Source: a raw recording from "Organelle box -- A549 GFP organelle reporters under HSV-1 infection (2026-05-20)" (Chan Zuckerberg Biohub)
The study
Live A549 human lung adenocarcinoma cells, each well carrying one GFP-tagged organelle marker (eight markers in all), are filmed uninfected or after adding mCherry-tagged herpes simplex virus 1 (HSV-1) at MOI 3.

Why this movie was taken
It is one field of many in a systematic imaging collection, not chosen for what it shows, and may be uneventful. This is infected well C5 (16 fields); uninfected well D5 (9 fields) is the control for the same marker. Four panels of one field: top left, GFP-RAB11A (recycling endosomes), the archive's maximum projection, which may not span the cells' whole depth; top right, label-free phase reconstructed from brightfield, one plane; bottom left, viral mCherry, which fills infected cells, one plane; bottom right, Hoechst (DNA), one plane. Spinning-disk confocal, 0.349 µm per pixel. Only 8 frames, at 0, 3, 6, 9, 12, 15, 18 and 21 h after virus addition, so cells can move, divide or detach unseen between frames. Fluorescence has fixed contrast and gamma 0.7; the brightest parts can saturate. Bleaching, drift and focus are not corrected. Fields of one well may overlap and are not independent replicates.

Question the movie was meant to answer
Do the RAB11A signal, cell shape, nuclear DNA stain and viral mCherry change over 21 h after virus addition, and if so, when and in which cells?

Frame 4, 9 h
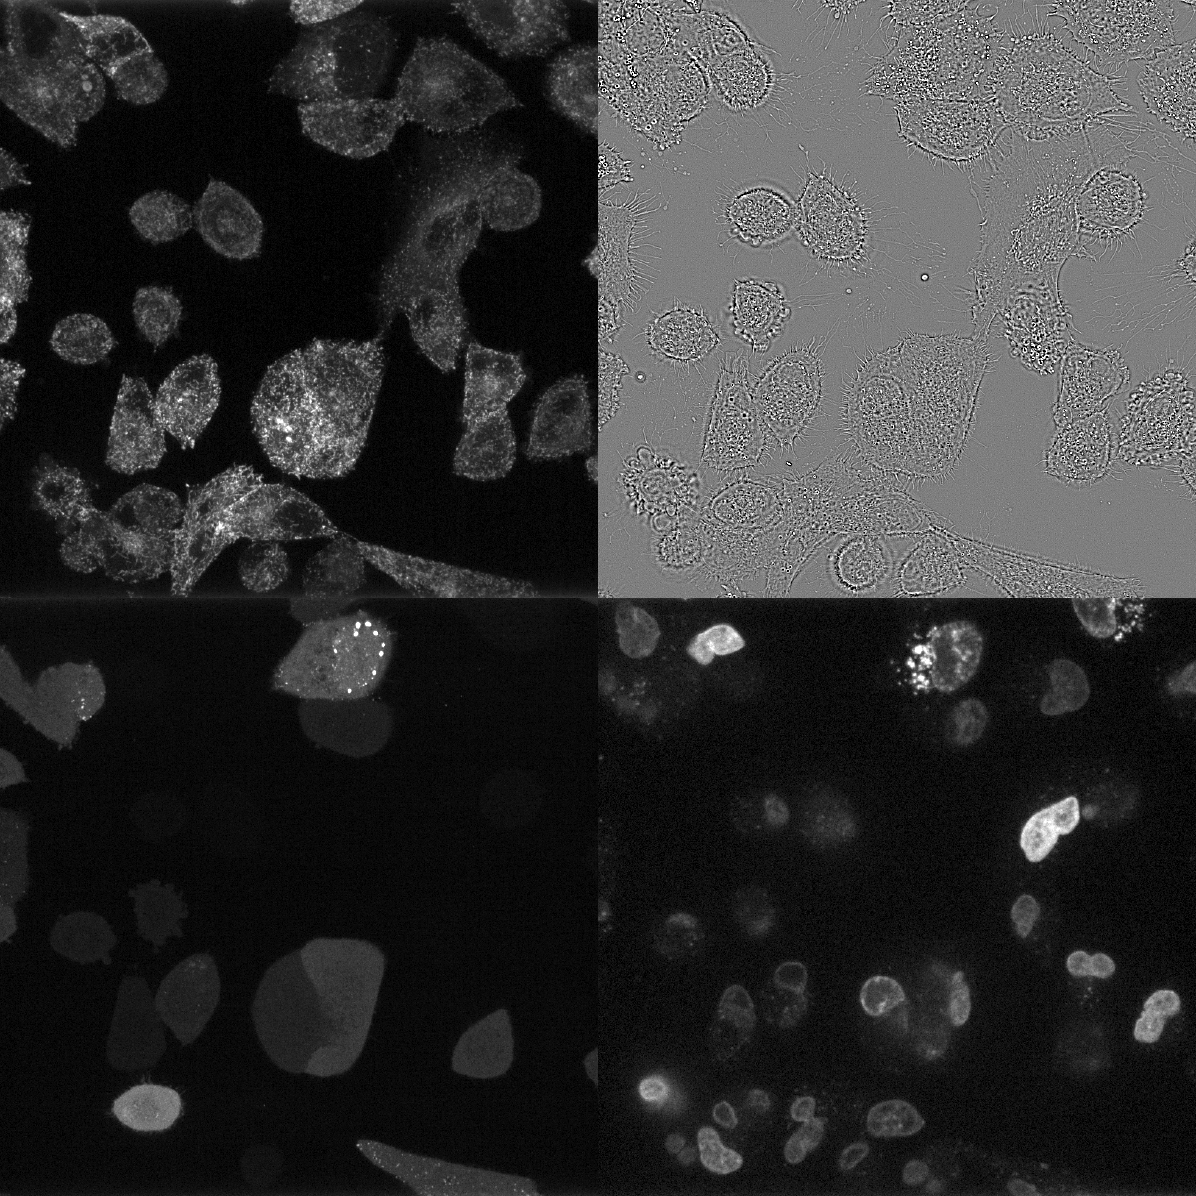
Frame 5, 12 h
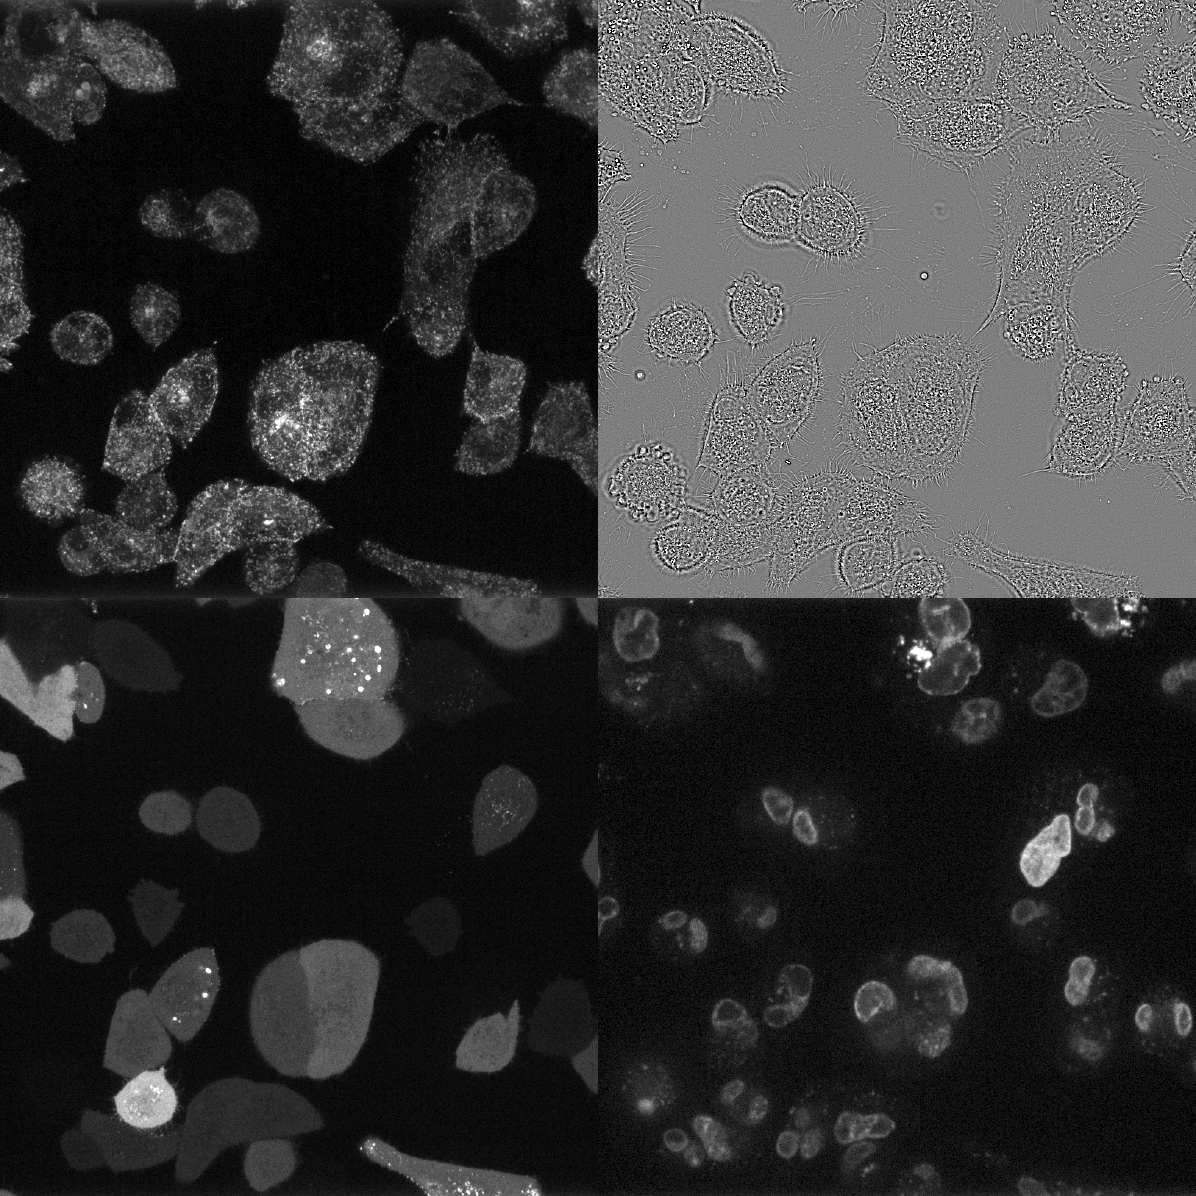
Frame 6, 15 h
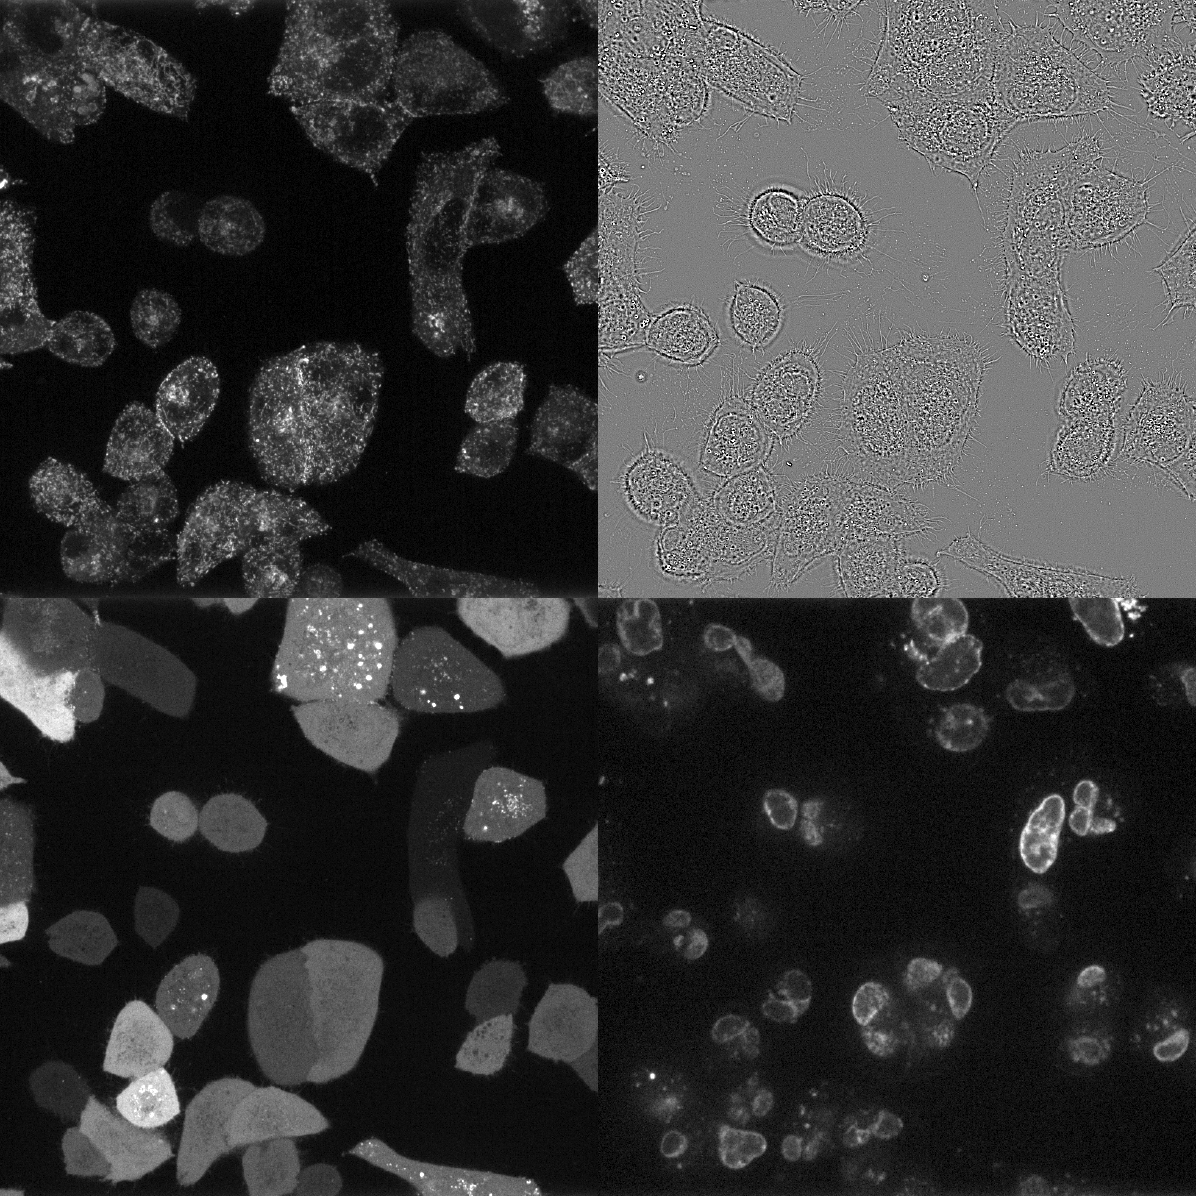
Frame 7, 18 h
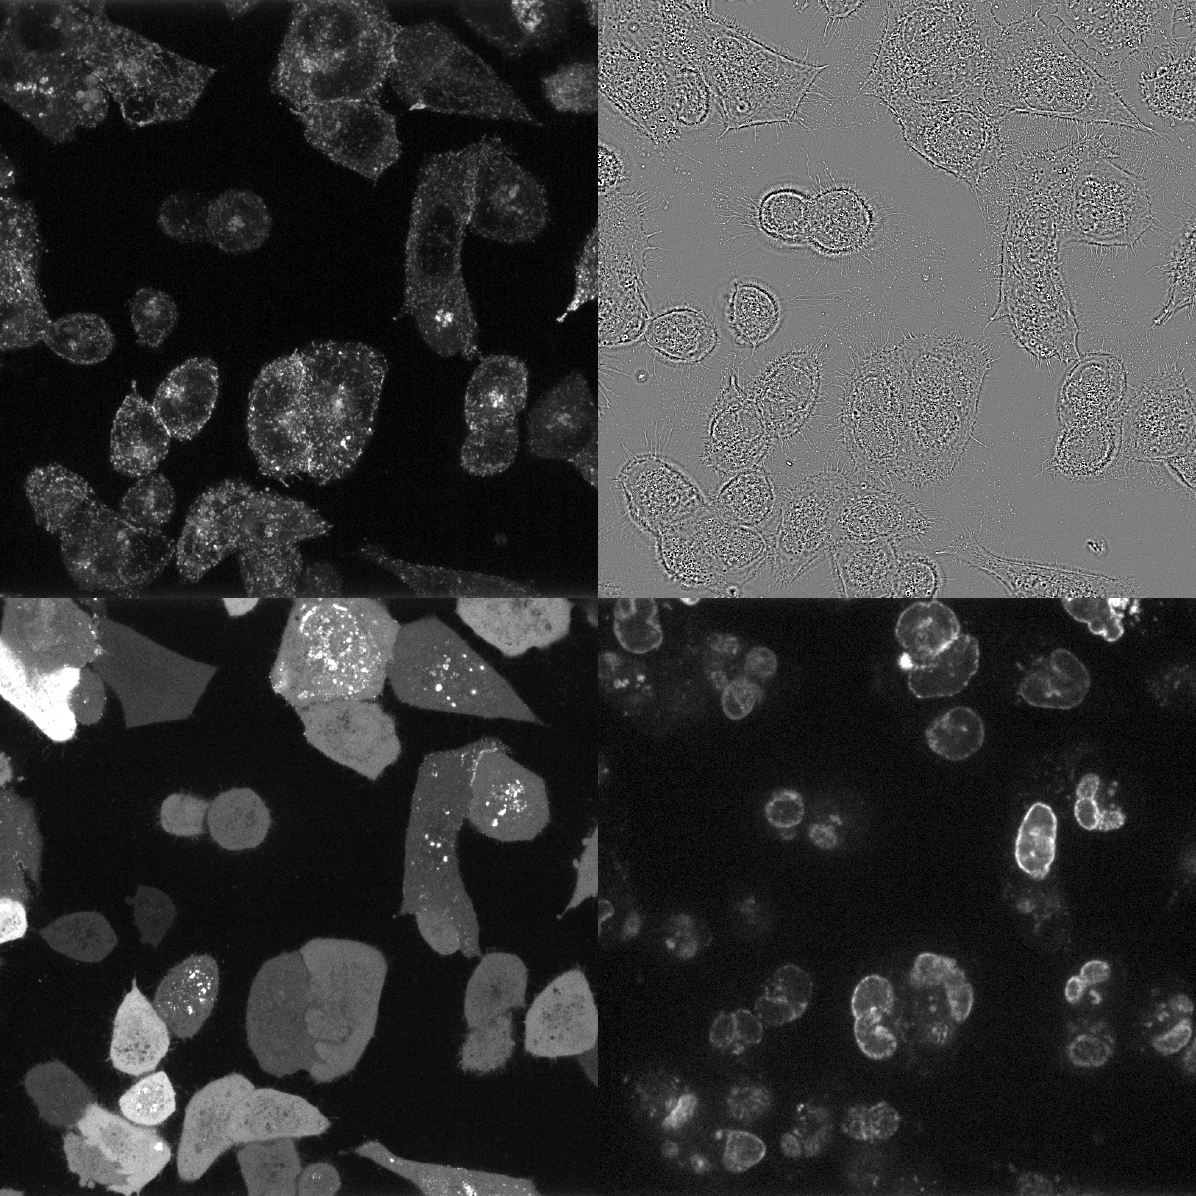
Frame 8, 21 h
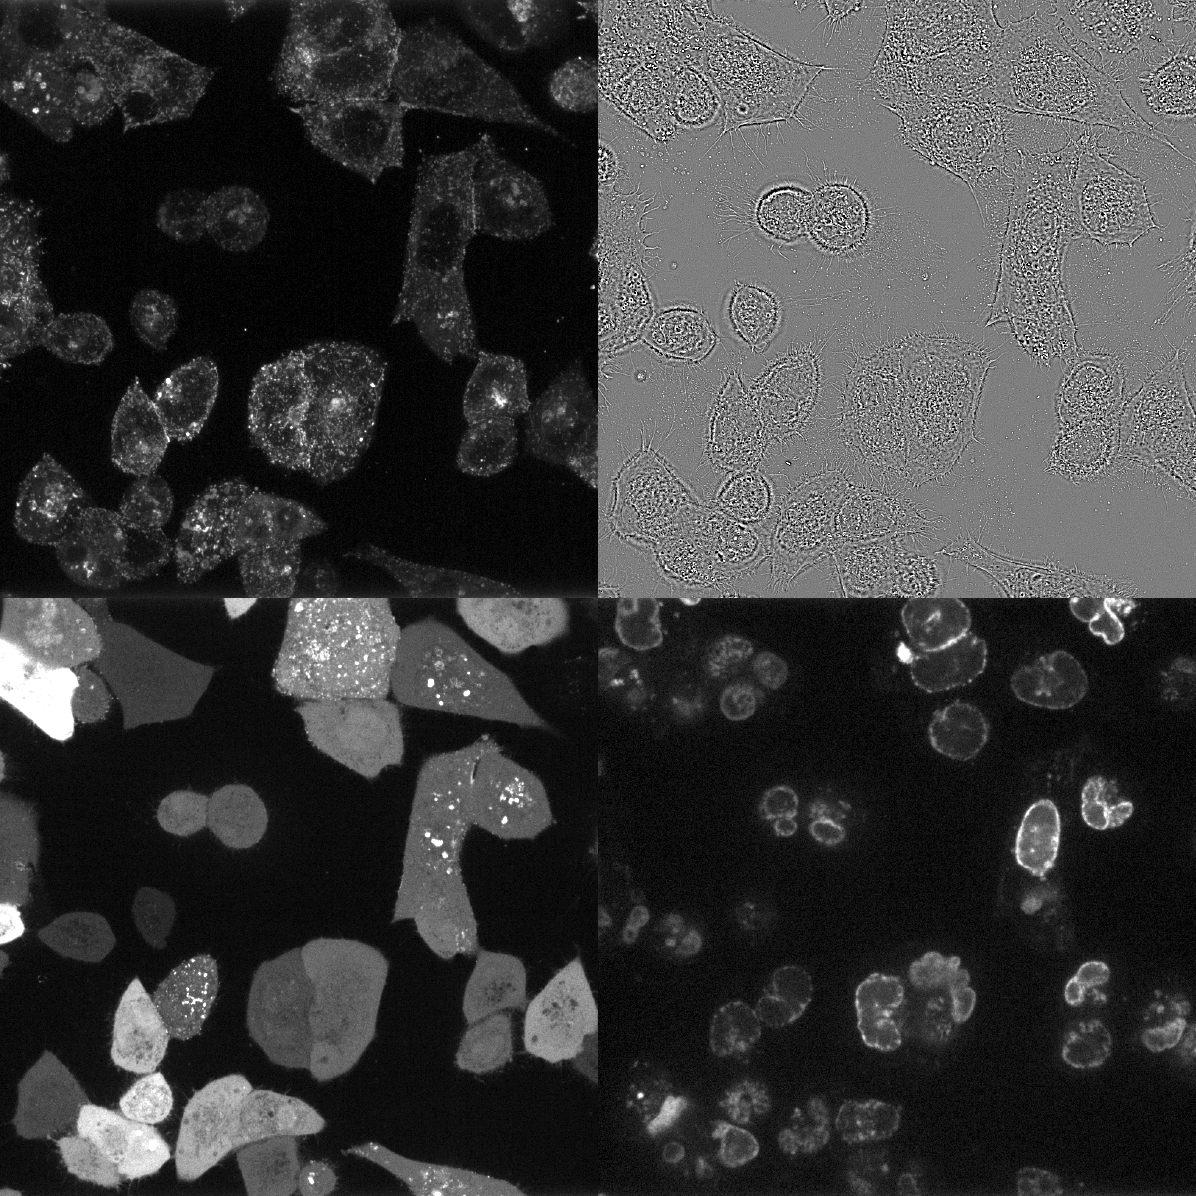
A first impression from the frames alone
RAB11A gathers into compact clusters late, well after contraction has ended. Seen: RAB11A is mostly scattered puncta early. Compact, often juxtanuclear clusters appear in some cells at 12 h and in many by 18 to 21 h. The notes measure strongly clustered area rising from about 0.1% to 1.4% of cell area, with 0.15% or less in three uninfected fields. Cell cover is flat from 9 h, so contraction alone does not explain the timing. Known: HSV-1 uses recycling endocytic membranes for its envelope. Inference: the clusters could be envelopment sites, collapsed recycling compartments, or the effect of rounding in a projection. Some clusters loosen again, so they may be dynamic.

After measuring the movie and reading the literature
Recycling endosomes bunch up late in herpes-infected cells
In 28 of 44 tracked lung cells from one herpes-infected well, a marker of the cell's recycling compartment had gathered into compact clumps by 18 to 21 hours, after most of the cell shrinkage was over, while two uninfected fields showed no comparable rise.

What could not be tested comes first. Nothing here marks the centrosome, viral glycoproteins, lysosomes or cell viability, and no uninfected cells were rounded on purpose. All infected fields come from one well. What the clumps are, and why they form, is therefore inference.

The observation holds. RAB11A marks the compartment that returns internalised membrane to the surface. It starts as fine scattered puncta and later gathers into one or a few compact clumps, usually deeper in the cell (deeper than average in 18 of 23 cells). Pooling three infected fields, 2 of 35 tracked cells are clustered at 9 h and 28 of 44 at 21 h. In the main movie itself the change is modest: 0 of 9, then 7 of 13, with only 3 strongly clustered; C_5_11 is clearest at 13 of 16. The result survives stricter tracking and three thresholds. Two uninfected fields show no comparable rise, though one drifts slightly up.

Contraction does not set the timing. In the main movie cell cover stops falling at 9 h. Fourteen cells of stable outline all later passed the 1% cutoff and 11 passed 2%, against roughly 25% and 17% for fixed masks in controls. Cell height was not measured, and the GFP is a projection, so vertical stacking could exaggerate clumps.

A link to each cell's own viral onset is suggestive only. Taking mCherry above 100 as onset, 0 of 20 cells are clustered 3 h before and 11 of 14 at 6 h after. Compared at equal clock time the link holds at cutoffs of 100 and 200 (p = 0.008, 0.021) but disappears at 60 (p = 0.94). Among infected cells at 21 h, more mCherry does not mean more clustering.

Other measurements limit the claim. The brightest signal does not grow in two of three fields, so this is redistribution, or loss of the dispersed pool, rather than accumulation. Control fields dim similarly, so bleaching alone is unlikely. Loosening is uncommon: 4 of 28 strong cells. mCherry is not enriched in clusters (0 of 22 cells), which gives no support to envelopment sites but is weak evidence from one plane.

The nearest paper opened, PMC7948757, shows early endosomes and lysosomes gathering beside the nucleus in HSV-1-infected fibroblasts, then dispersing. A coronavirus compacts the Rab11 compartment, and Rab11 supports HSV-1 yield. My searches found no live RAB11A course in HSV-1 infection. What remains new is the marker, the lateness after contraction, and the persistence: a new case of a known kind.

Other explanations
Rounding or height in the projection, about 12% as main cause. For: infected cells are contracted, clusters lie centrally, and isolated round uninfected cells show a small central spot (0, 0.97, 0.66%); two further control regions gave 3.59 and 1.62% but were merged multi-cell areas. Against: 14/14 shape-stable cells cluster later; no correlation at 21 h with circularity (rho 0.11, p = 0.48) or area (-0.18, p = 0.24). Height was not measured, so stacking in z could exaggerate clusters.
Lysosomal, autophagic or degenerative deposition of GFP-RAB11A, about 20%: some late objects are large round bodies; untested.
Loss of dispersed or cytosolic signal leaving a stable core visible, about 15% as a main contributor: the brightest area does not rise in 2 of 3 fields. Seen clumps appearing where none stood out before argue against it being everything.
Bleaching, display or threshold, about 3%: controls dim similarly (median 349 to 232, 328 to 262) without the effect; three thresholds agree. Saturation (9-38% of cluster pixels at 21 h) would understate clusters.
Bleed-through, about 2%: mCherry ratio 0.94. Hoechst ratio in blobs is 1.1-1.5 at 21 h, as expected from projection over nuclei, though faint cytoplasmic Hoechst spots are not excluded.
STING-type innate membrane clustering: untestable here.
(These are not exclusive and may act together.)

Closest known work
Nearest: PMC7948757 (opened). Timestamp HSV-1 in human fibroblasts: Rab4a and EEA1 endosomes, and lysosomes, gather at a juxtanuclear gC-rich region, then respread at stage 4 as the Golgi fragments; cells round at stages 3-4. Same: infection-staged gathering of endosomes. Differs: no Rab11 found in the passages read, different cells, gathering starts earlier and disperses late. Left as new: the RAB11A marker, live tracking in A549 over 21 h, gathering after contraction, mostly persisting (24 of 28 strong cells).
PMC9124743 (opened in part): a coronavirus compacts the Rab11 pericentrosomal compartment in Vero cells; same marker and change, different virus.
PMC4345966 (opened in part): Rab11 depletion lowers HSV-1 yield 12.5-fold; no Rab11 imaging course in the passages read.
PMC8262985 (opened in part): transferrin-receptor recycling membranes as HSV-1 envelope source; knock-down study.
PMC11265375 (opened in part): HSV-1 makes one centrosomal assembly compartment in neuronal cells, dispersed peripheral sites in epithelial cells; no Rab11 in passages read.
PMC9327678 (opened in part): viral vhs-GFP in juxtanuclear clusters at 8-10 h.
PMC12607867 (opened) and PMC6692634 (opened): nothing relevant on Rab11 found in HSV-1 imaging (no match; reference list only).
PMC7516400 (listing only): cytomegalovirus rearranges recycling compartment. PMC9262197 (listing only): HSV-1 organelle remodelling by X-ray tomography.

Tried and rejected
Absolute thresholds: no rise in main or C_5_15, so no claim of absolute accumulation. Frame-wide median thresholds: dominated by expression differences. Random windows: cross cell borders; rise in main and C_5_11, none in mean for C_5_15. Distance to Hoechst nuclei: uninformative in projection. First segmentation over-split cells, merged before tracking; three bad tracks dropped and a strict subset of 24 re-tested. mCherry level, roundness and area at 21 h: no prediction. Onset-lock at a low mCherry cutoff (60): failed, p = 0.94. Two cells first crossed 1% 6-9 h before dated onset, probably noise at the 1% cutoff or edge signal, not resolved.

